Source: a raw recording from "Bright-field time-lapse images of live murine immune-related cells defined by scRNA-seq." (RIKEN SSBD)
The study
The depositors filmed single live mouse cells in bright field, then isolated each with an automated cell picker and assigned its type by single-cell RNA sequencing. One set covers three cell lines (T cell, leukemia, hematopoietic progenitor), the other primary blood cells (CD4+ T, CD8+ T and B cells).

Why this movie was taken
It is one recording of many in a collection pairing label-free movies with sequencing-defined cell types; it was not chosen for a particular event. This cell was typed as the hematopoietic progenitor line; the three lines were apparently imaged as a mixture (inferred from the file name). Greyscale transmitted light, Nikon Ti2-E, 20x objective, one focal plane, single panel. There is no marker; brightness is optical contrast and depends on focus. 30 frames, 1 min apart, 0 to 29 min. The field is 32 x 32 µm, enlarged 4x to 0.08 µm per pixel, so fine detail is interpolated. The crop appears re-centred on the cell, so travel across the dish cannot be read. No treatment or stimulus is recorded; medium, temperature and substrate are unknown. No frames were dropped or averaged.

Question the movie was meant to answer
What do the outline, size and internal texture of this cell look like over 29 min, and do they change?

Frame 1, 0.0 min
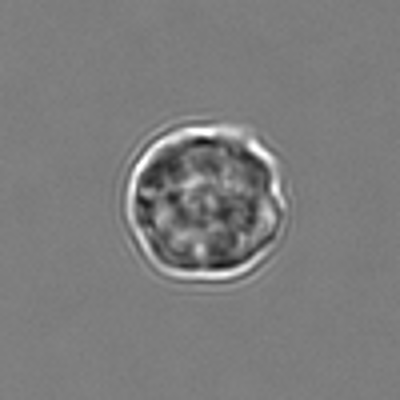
This is a single mouse hematopoietic progenitor cell, from a line that in culture normally grows in suspension or only loosely attached. Under the plasma membrane of such cells, a thin actomyosin cortex pulls against the pressure of the cytoplasm and keeps the cell round. Where the cortex weakens or detaches, the membrane can swell out as a bleb; where actin polymerises against it, the cell pushes out a ruffle or lamellipodium. Inside, a large nucleus typically leaves a narrow cytoplasm crowded with mitochondria, vesicles and granules. With no stimulus recorded, the movie probes how much this cell reshapes itself and rearranges its contents unprompted over 29 min.

At the start the cell is nearly round, about 12 µm across, with a sharp, continuous edge over most of its perimeter, consistent with an intact membrane and a cortex under tension. One side is less regular: the outline is faceted and slightly indented, and next to the indentation a low bulge holds paler, smoother contents, probably organelle-poor cytoplasm. It could be a shallow bleb or an actin-driven protrusion; its lifetime should help separate them. The interior is coarsely mottled by organelles and perhaps chromatin, but no nuclear boundary can be assigned, and nothing suggests division or death.

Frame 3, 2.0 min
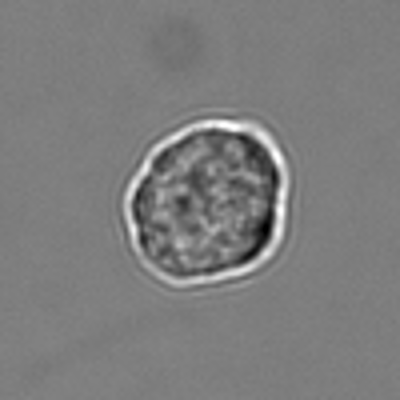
The progenitor is reshaping its surface from minute to minute, with no lasting front or rear yet. The pale bulge is gone by 1 min, when the outline is smooth apart from one flattened side. By 2 min the cell is slightly elongated, and shallow dents mark the side opposite the former bulge. Local changes in cortical contraction could produce this, drawing one patch of membrane in while pressure rounds out another.

The bulge's start was not recorded, so its lifetime is unknown, but its loss within a minute is fast enough for a bleb: blebs in other cells expand in 10–30 s and retract over 1–2 min (PMC4632591). A brief ruffle is not excluded. The bulge may also have turned out of view: the mottling is so rearranged that individual organelles cannot be followed, as would happen if a loosely attached cell rolled, and the cell moved about 7 µm past faint background texture between 1 and 2 min. Organelle transport or a focal shift could contribute too. The edge stays continuous, and the slight enlargement could be flattening or focus rather than a gain in volume.

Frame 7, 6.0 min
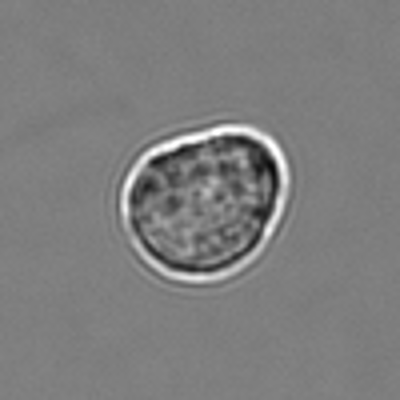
The progenitor keeps deforming locally and then recovering its rounded shape, so its cortex is active but has not settled into a stable polarity. It rounds up slightly oval at 3 min, then pushes one end into a blunt, tapered protrusion at 4 min that is largely absorbed by 5 min. By then a sharp notch has opened on the flank, with a small shoulder beside it. At 6 min the notch is gone, and the outline is smooth except for one flattened side.

A cortex that contracts or loosens in patches would probably produce this, with pressure bulging neighbouring membrane; the notch could be the neck of a bleb or the base of a ruffle. The protrusion and the notch each stand out in a single frame, so each lives under two minutes, too briefly sampled to tell these apart.

The mottling again changes too much to follow organelles, and its finer look at 6 min may partly reflect focus. The cell travels steadily past faint background marks, about 3–6 µm each minute on one broad heading. Passive drift or rolling of a loosely attached cell would explain this and the changing texture together; crawling is not excluded. Diameter remains near 12 µm, giving no evidence of sustained swelling.

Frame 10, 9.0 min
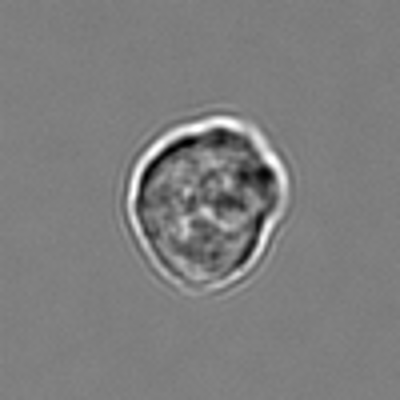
The progenitor keeps deforming, but some of its shape changes now last longer than a minute. The side already flattened at 6 min bends inward by 7 min and narrows to a small cleft at 8 min, a progression that would fit local cortical contraction or bulging of the membrane on either side. The opposite pole tapers to a blunt corner by 8 min and is still tapered at 9 min, hinting at a brief polarity. The cell is still moving past the background at about 4–6 µm/min, but on roughly the heading it already had before the taper formed, so the taper did not set its course.

By 9 min the cleft has largely smoothed out, and a low knob about 5 µm wide stands on the flank between two indentations. Pressure-driven blebbing could produce it, but dark material at its base and its unknown lifetime leave a ruffle possible. The one-sided, short-lived cleft argues against cytokinesis.

The interior looks coarser, probably from organelles shifting with the deformation, or from rolling or defocus. The edge stays continuous, with no clear swelling.

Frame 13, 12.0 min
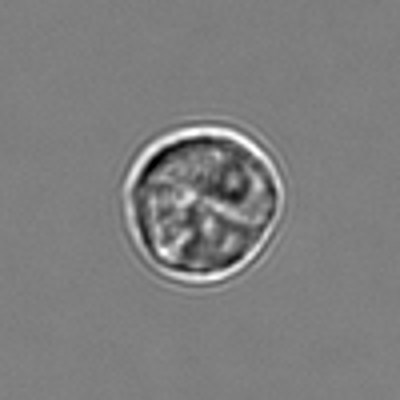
The progenitor's cortex pulls its protrusions back in, deforms once more on another side, and then restores an almost round cell. By 10 min the knob has nearly merged into the flank and the tapered pole has blunted, so the polarity hinted at earlier did not last. The knob's short life fits bleb retraction by a rebuilt actomyosin cortex, though a collapsing ruffle or a turn of the cell could look similar. At 11 min a broad indentation between two shoulders marks a different flank, about a third of the way round the edge from the former knob, probably another patch of uneven cortical tension. It is gone by 12 min, leaving only slight corners.

The interior now shows a pale band running from the centre toward the margin, beside a dark-rimmed, ring-like body 3–4 µm across. The band could be a nuclear fold, a strip of organelle-poor cytoplasm or a surface crease seen face-on; the ring could be a vacuole or nucleolus, and focus may shape both. Their persistence will be informative. At about 12 µm across, the cell shows no net swelling.

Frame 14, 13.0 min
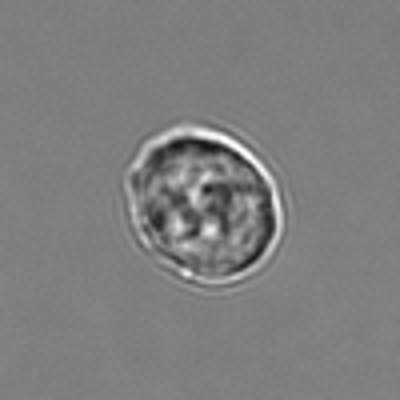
The progenitor breaks its round shape again, now along a single flank, while the opposite side stays smooth and convex. The cell has become slightly oval, about 13 by 11 µm. The disturbed flank has flattened and carries small corners and a shallow notch, and parts of its edge look doubled, with a thin strip between the outer edge and the mottled interior. That strip could be a low bleb where membrane has lifted off the cortex, or a thin actin-driven ruffle or fold seen edge-on. The smooth opposite side suggests that cortical tension differs around the cell, but one frame does not establish a lasting polarity.

The pale band and ring-like body are no longer recognisable. A dark curved patch near the centre might be the ring displaced, but the match is uncertain. Losing both within a minute favours a transient crease, rolling or a focus change over fixed internal structures, though a nucleolus or vacuole could simply have turned out of focus.

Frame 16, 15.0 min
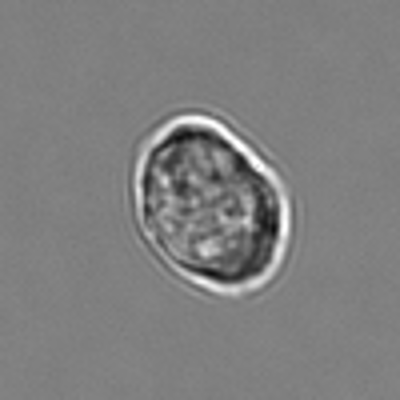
The progenitor moves its deformation to the opposite flank and becomes more elongated. By 14 min the flank disturbed at 13 min has rounded out, and its doubled edge is no longer evident, as expected for a retracted bleb or collapsed ruffle. A low pale cap remains near one pole, then is absorbed by 15 min. The formerly convex side has now flattened and dents slightly beside a broad shoulder, so the asymmetry in cortical tension inferred at 13 min did not last.

The cell is now about 14 by 11 µm, longer without clearly widening, which fits squeezing or a changed viewing angle better than swelling. A dark crescent about 2 µm wide separates the mottled interior from the shoulder's edge. Cytoplasm pushed into a bulge could form it, as could membrane curving out of focus. A pale patch lies near the far end at both 14 and 15 min, possibly a vacuole or organelle-poor pocket. The mottling around it does not match between the two frames, however, so a second patch appearing in a similar place by chance is as likely as one that survived the reshaping.

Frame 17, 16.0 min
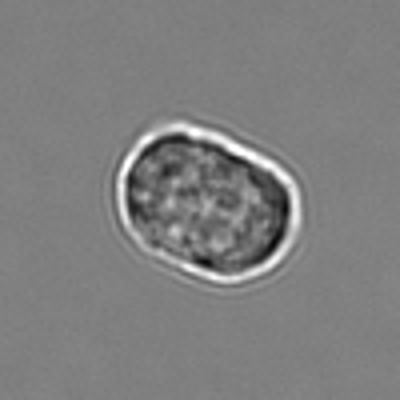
The progenitor holds its elongated form for a second minute but turns its long axis by roughly 30°, staying about 14–15 µm long and 10–11 µm wide. The flattened flank and its broad shoulder persist and tilt in the same sense, so the cell probably rotated partly as a unit. Redistribution of cortical tension could also have lengthened it along a new axis, and the flank has changed too: its dent has smoothed into a nearly straight edge.

With the opposite flank also flattened, the cell is now barrel-shaped with two rounded ends. Tension along both flanks could hold it this way, but the ends do not yet distinguish a front from a rear, and no furrow suggests cytokinesis.

The dark crescent narrows as grey, mottled material approaches the shoulder's edge. Cytoplasm and organelles may be refilling the bulge, although tilt or focus could contribute. The earlier pale patch cannot be matched confidently, which weakens the case that it marks a stable structure.

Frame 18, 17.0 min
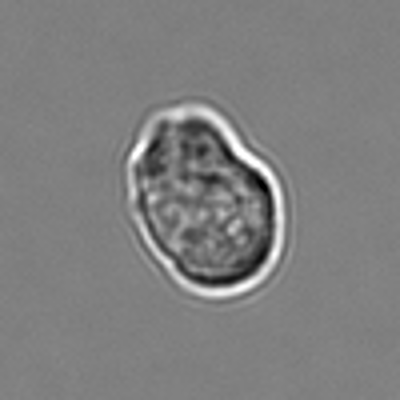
The progenitor breaks its barrel symmetry and becomes pear-shaped, with a blunt lobe about 8 µm wide at one end and a broader, smooth, rounded body at the other. One flank has bent inward where the two meet, while the opposite side has only a small corner and a thin, faint stretch of edge, perhaps a low fold or bleb. Contraction of the cortex at this shoulder, with cytoplasm pushed into a softer end, would probably produce this shape; actin-driven extension of the lobe is also possible. Dark, granular material already fills the lobe, so it is not simply an organelle-free bleb.

The cell is now about 15–16 by 11–12 µm, and its long axis has turned again, by roughly 40°, through rolling, reshaping or both. This is the clearest end-to-end asymmetry so far, but whether it lasts will decide if it is polarity. The one-sided waist does not indicate cytokinesis. A dark bar at the lobe's base could be a surface crease or the margin of the nucleus.

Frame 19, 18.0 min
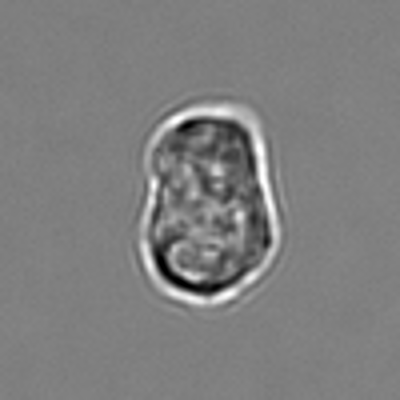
The progenitor keeps its elongated form, about 16 by 11 µm, but becomes less pear-shaped as the narrow lobe broadens from roughly 8 to 9 µm. The lobe still sits at the same end, so the asymmetry has outlasted one minute, though weakly. Mottled material fills it without an obvious boundary at its base, as expected if cytoplasm and organelles are moving into a softened end.

The sharp bend at 17 min has relaxed into a nearly straight flank, while the opposite flank now has a shallow notch below a smooth, faint-edged bulge, possibly a low bleb or fold. Cortical contraction has probably shifted sides, although a rolling cell could show the same change, and its long axis has turned by about 20–25°. The waist remains about 9 µm wide, with no cytokinetic furrow.

The dark bar is gone, favouring a transient crease or focus effect. A pale-rimmed body 3–4 µm across appears in the broader end; it may be a vacuole, a nuclear lobe or a fold, and cannot be linked to the ring seen at 12 min.

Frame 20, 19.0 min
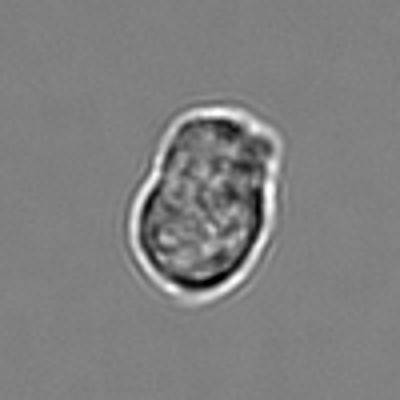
The progenitor keeps its two ends distinct for a third frame and puts out a new protrusion at the narrower one, so this asymmetry is its most durable so far. A knob about 3 µm wide now stands at the shoulder of the lobe, set off by a small notch on each side, while the faint-edged bulge on the opposite shoulder has flattened. A low bleb retracting as cortex weakens elsewhere would fit, but the knob already holds dark, mottled material, so a ruffle or small pseudopod is equally possible.

The broader end has lost its corners and become smoothly convex, as expected if the cortex there has evened out its tension. The bend between lobe and body remains on the flank notched at 18 min, so that waist may be a persisting site of contraction, although rolling could also have altered its profile. The cell stays about 15–16 by 11 µm, with no sign of swelling.

The pale-rimmed body is no longer recognisable, which favours a fold or focus effect over a stable vacuole. In this minute the cell moves about 2 µm past the background, directly away from the knobbed, narrower end. If the cell is polarised, that end is therefore the rear, like the uropod of migrating human hematopoietic progenitors (PMC4620509), rather than a front. The cell was already moving this way while round, so passive drift could give the same alignment.

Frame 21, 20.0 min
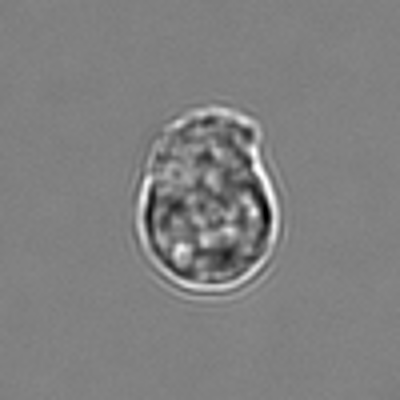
The progenitor draws in most of its knob but keeps a narrower, active end opposite a smooth, rounded one, so the asymmetry that emerged at 17 min has now lasted four frames. The knob has shrunk to a small dark hook, 1–2 µm wide, overhanging an indentation on the same shoulder. Rebuilt cortex pulling back a bleb would produce this, as would a ruffle folding or collapsing.

The waist on the other flank has filled out, so the persistent contraction site suggested at 19 min now looks unlikely. From that flank round much of the narrow end the edge has become thin and faint, with mottled material reaching almost to it, while the broad end keeps a firm rim. Cytoplasm has probably pushed into a thinner, flatter margin at the narrow end, although tilt could also soften the edge.

The cell has shortened from 15–16 to about 14 by 11 µm, and its axis has turned by roughly 20°. It again moves only about 2 µm past the background, with the narrow end trailing. A pale body about 2 µm across in the rounded end may be the patch seen nearby at 19 min, perhaps a vacuole, but the match is uncertain.

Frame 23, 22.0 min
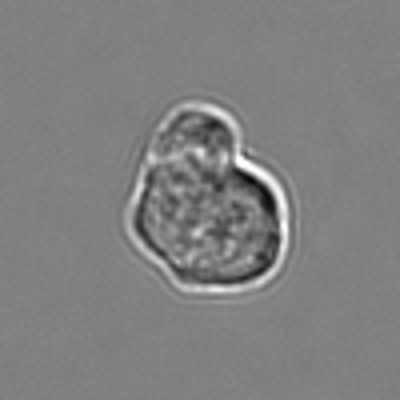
The progenitor concentrates its deformation at the narrow end, turning a broad taper into a distinct lobe, so the asymmetry has now lasted six frames. By 21 min the hook merges into a squared-off end, and the indentation beneath it becomes a concave shoulder. By 22 min this has sharpened into a deep notch, with the lobe rounded and narrowed to about 7 µm. Cortical contraction at the neck, with pressure rounding the cytoplasm beyond it, would probably do this; actin-driven extension or rolling could contribute. The cell creeps only about 1–2 µm past the background up to 21 min, then probably shifts about 9 µm by 22 min with the lobe trailing, so a rear-end, uropod-like contraction is another possibility, though passive drift could carry the cell just as well.

A pale line now crosses the lobe's base, perhaps a surface crease or cortex left behind when membrane bulged outward. The lobe contains mottled material, so it is not an organelle-free bleb. The opposite flank bends only slightly, which argues against cytokinesis.

The formerly smooth end has gained flat facets and a shallow dent, so cortical activity is not confined to the lobe. The pale body seen there is no longer recognisable, and the cell remains about 15 µm long.

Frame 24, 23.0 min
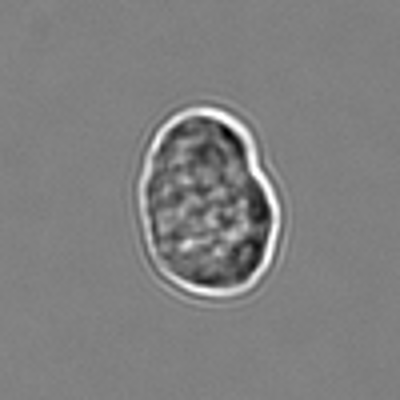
The progenitor relaxes its constricted neck within a minute and merges the lobe back into a smoother, egg-shaped body. The deep notch has opened into a shallow bend on the same flank, while the narrow end has widened from about 7 to 8–9 µm and the body has slimmed from roughly 12–13 to 11 µm. Relaxing cortical contraction at the neck, with cytoplasm flowing from body to lobe, would probably do this, though rolling could also change the profile. The reversal further weakens any case for cytokinesis.

The pale line at the lobe's base is gone, favouring a transient crease over a lasting internal boundary. The broad end has lost its facets and dent, as expected if cortical tension has evened out there. A dark-rimmed body about 2 µm across now lies near that end's margin, perhaps a vacuole or fold.

The end-to-end asymmetry survives, more weakly, for a seventh frame, and the cell remains about 15 µm long without evident swelling.

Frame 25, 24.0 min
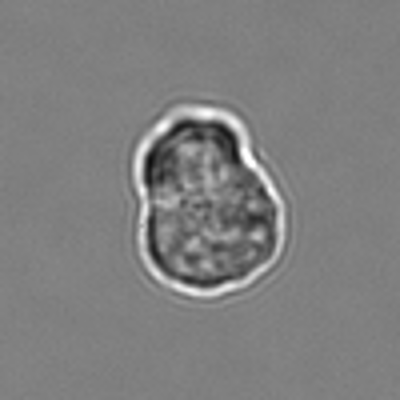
The progenitor squares off its narrow end into a lobe again, so the asymmetry enters an eighth frame and the relaxation at 23 min was only a pause. The bend on one flank sharpens and a shallow dent opens on the other, setting off a blunt lobe about 8–9 µm wide. Renewed cortical contraction near the lobe's base, with pressure filling the cytoplasm beyond it, would probably do this; actin-driven broadening of the end or rolling could also contribute.

The two dents are offset by about 3 µm along the cell and the waist remains nearly as wide as the lobe, so this is not a convincing cytokinetic furrow. The lobe's rim has become thicker and darker-lined, perhaps because that end has rounded up or lifted out of focus. Mottled material still fills it.

The broad end flattens and dents slightly on one side, so cortical activity again extends beyond the lobe. The dark-rimmed body cannot be matched confidently, and length stays near 15 µm, without evident swelling.

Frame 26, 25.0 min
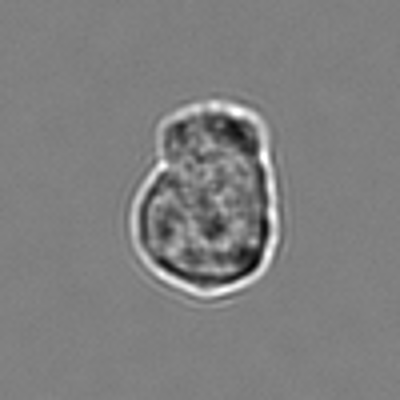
The progenitor sharpens its blunt end into a short, cap-like lobe for a ninth frame of end-to-end asymmetry, but the deepest constriction has switched flanks. The formerly shallow side now has a sharp notch about 2–3 µm nearer the lobe's tip, while the previously sharp bend has relaxed to a slight kink. Cortical contraction could have moved across the neck, with pressure bulging the membrane beyond it. Because the outline is almost mirrored, the cell rolling about its long axis could explain the switch just as well.

The lobe is about 8 µm wide and 5 µm long, and dark granular material fills it, so organelles have entered or remained there. Its thick rim has thinned, which weakens the idea that this end was simply rounding up. The two indentations are now nearly level, but the neck, also about 8 µm wide, is scarcely narrower than the lobe and is indented mostly on one side, so cytokinesis is still unsupported. The broad end has exchanged its dent for a blunt corner, and length stays near 15 µm.

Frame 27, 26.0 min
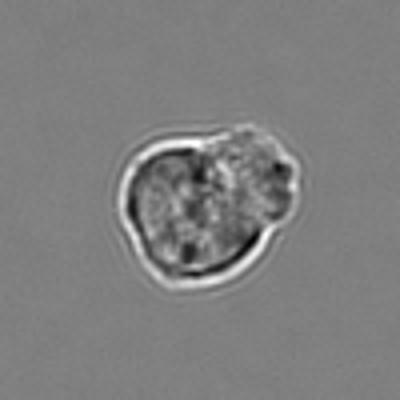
The progenitor seems to turn its blunt lobe into a thinner, irregular protrusion, while the rest of the cell stays rounded and sharply edged. The lobe's strong rim has become faint and ragged over about 8 µm, and finely granular material reaches almost to it. A thinner margin refracts less light, so the cell has probably flattened this end into an actin-driven ruffle or broad pseudopod. A single pressure-driven bleb should look smoother and clearer, though clustered small blebs or tilt out of focus remain possible.

Within the protrusion, dark contents are now confined to a small knob 4–5 µm wide at the tip, perhaps a thicker fold or trapped organelles. The sharp notch has opened into shallow shoulders, arguing further against cytokinesis.

If this is the same lobe, the asymmetry enters a tenth frame, but its axis has swung by roughly 55–60°, probably partly by whole-cell rotation. The protrusion no longer trails: the cell moves nearly 6 µm past the background, roughly sideways to it. The cell is slightly shorter, about 14–15 µm, and the traceable edge gives no clear sign of lysis.

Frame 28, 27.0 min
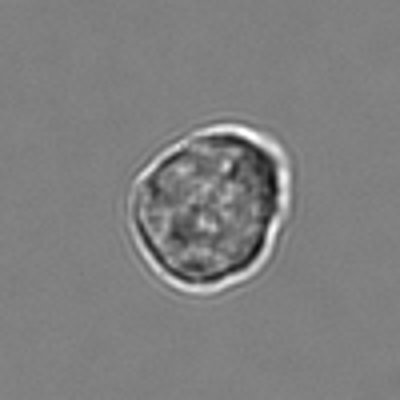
The progenitor pulls in its ragged protrusion within a minute and returns to a nearly round form, leaving little of the end-to-end asymmetry it had shown for about ten minutes. Where the margin was faint and granular, a strong, continuous edge with a dark inner band now follows the cell's curve, leaving only a shallow dent on the flank. A collapsing ruffle or retracting cluster of blebs, with actomyosin cortex tightening behind it, would probably do this. The cell could also have rolled so that the lobe now points along the viewing axis, in which case the asymmetry is hidden rather than lost.

The cell has shortened from about 14–15 to 13–14 µm and is about 12 µm wide, consistent with retraction rather than swelling, and its restored edge argues further against lysis. Roughly opposite the lost protrusion, a small corner and a thin, faint stretch of edge may mark a new low bleb or fold. The lobe may therefore have been only a transient polarity, with no evidence that it became a stable front.

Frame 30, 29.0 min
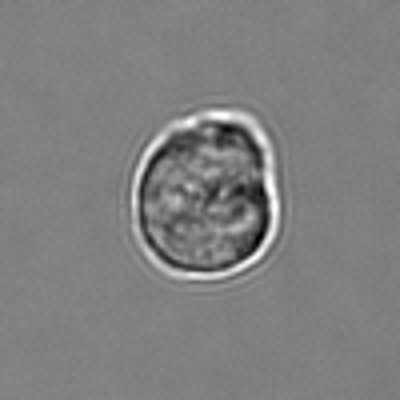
The progenitor pushes out another lobe and largely draws it back within two minutes, so its cortex stays active to the end. At 28 min a rounded dome about 7 µm wide and 3 µm tall stands on the body, its edge thin and smooth beside the thick rim elsewhere. This fits pressure bulging a weakened patch of cortex better than the ragged protrusion at 26 min did. Granular material already fills it, however, so a broad pseudopod remains possible. By 29 min it is a low cap under a strong rim, probably because actomyosin contraction pulled it in, although tilt could thicken the rim too.

The dome rises close to the direction in which the narrow end pointed from 17 to 25 min, so the same end may be active again, but rolling prevents identifying it as the same lobe, or matching it to the thin-edged stretch at 27 min.

The cell ends about 13–14 by 11–12 µm, intact, with no evident net swelling, division or stable front. A curved pale band beside the dented flank may be a crease or nuclear fold. Over 29 min, the outline and texture changed repeatedly while size stayed broadly similar.

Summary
A cell like this probably holds its shape by balancing a contractile actomyosin cortex against cytoplasmic pressure. Where cortical tension is uneven, membrane bulges or dents; actin assembly can also push out ruffles or lobes. Neither cortex nor actin is labelled, so these mechanisms are inferred.

From 0 to 14 min the progenitor stayed roundish, about 12–13 µm across. It formed bulges, notches, a cleft (7–8 min) and a knob (9 min), mostly lost within one or two minutes. By 15 min it had elongated, reaching about 16 by 11 µm at 18 min. A narrower, active end opposed a broader one from 17 to about 25 min, its neck tightening at 22 min, relaxing at 23 min and re-forming at 24 min. A ragged protrusion at 26 min, probably at the same end, was withdrawn by 27 min. Another lobe rose at 28 min and was a low cap by 29 min. The cell ended about 13–14 by 11–12 µm, without division or lysis.

The cell also travelled past faint background marks on one broad heading, in every minute that could be measured: about 3–9 µm/min from 1 to 15 min, 1–4 µm/min from 15 to 21 min, and 6–10 µm/min in four later minutes. A T cell on the same plate stayed largely in place. Two other progenitors drifted the same way, and this cell moved fast while round, so passive drift or rolling is likelier than crawling.

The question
The movie answers this partly. For outline the answer is clear: it changes repeatedly, from nearly round (0 min) through oval with an uneven flank (13 min), elongated (18 min) and lobed (24 min) to rounded with a low cap (29 min). For size the answer is moderate: length varied from about 12 to 16 µm, while width stayed mostly 10–12 µm. Projected area rose from about 110 µm² to 118–131 µm² while the cell was asymmetric (17–26 min), and ended near 118 µm². A spheroid with these axes has a similar volume at 0, 18 and 29 min (about 900 µm³), so elongation without net swelling fits, though one focal plane cannot prove it. For texture, the mottling renews almost completely between frames. The same-plate T cell kept recognisable vacuoles throughout, so frame rate alone does not explain the loss; rolling, focus and organelle movement cannot be separated, and the nucleus cannot be identified.

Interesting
1. The progenitor changed from brief, scattered deformations to about ten minutes of end-to-end asymmetry, then nearly rounded up. From 17 to 22 min it moved with the narrow end trailing, so that end, if polarised, resembles a uropod, the rear of migrating human hematopoietic progenitors (PMC4620509), more than a front. I am moderately sure of the shape change but unsure it is polarity, because drift and rolling could mimic it. Uropod, myosin and F-actin reporters, with travel recorded on adhesive and non-adhesive surfaces, would test it.

2. Most larger lobes held granular material, and the narrow end's margin alternated: faint at 20, 22 and 26 min, strong at 23 and 24 min, thin but smooth on the dome at 28 min. The cell may use both actin-driven protrusions and blebs that fill with cytoplasm, the rim strengthening on retraction. Confidence is low to moderate. Membrane and F-actin imaging every few seconds, with myosin or Arp2/3 inhibition, could separate them.

3. The neck's deepest constriction changed flanks between 24 and 25 min, almost mirroring the outline. Either contraction moved or the cell rolled about its long axis. Confidence in either is low. Surface-bound beads, a nuclear dye and fast z-stacks would distinguish them.

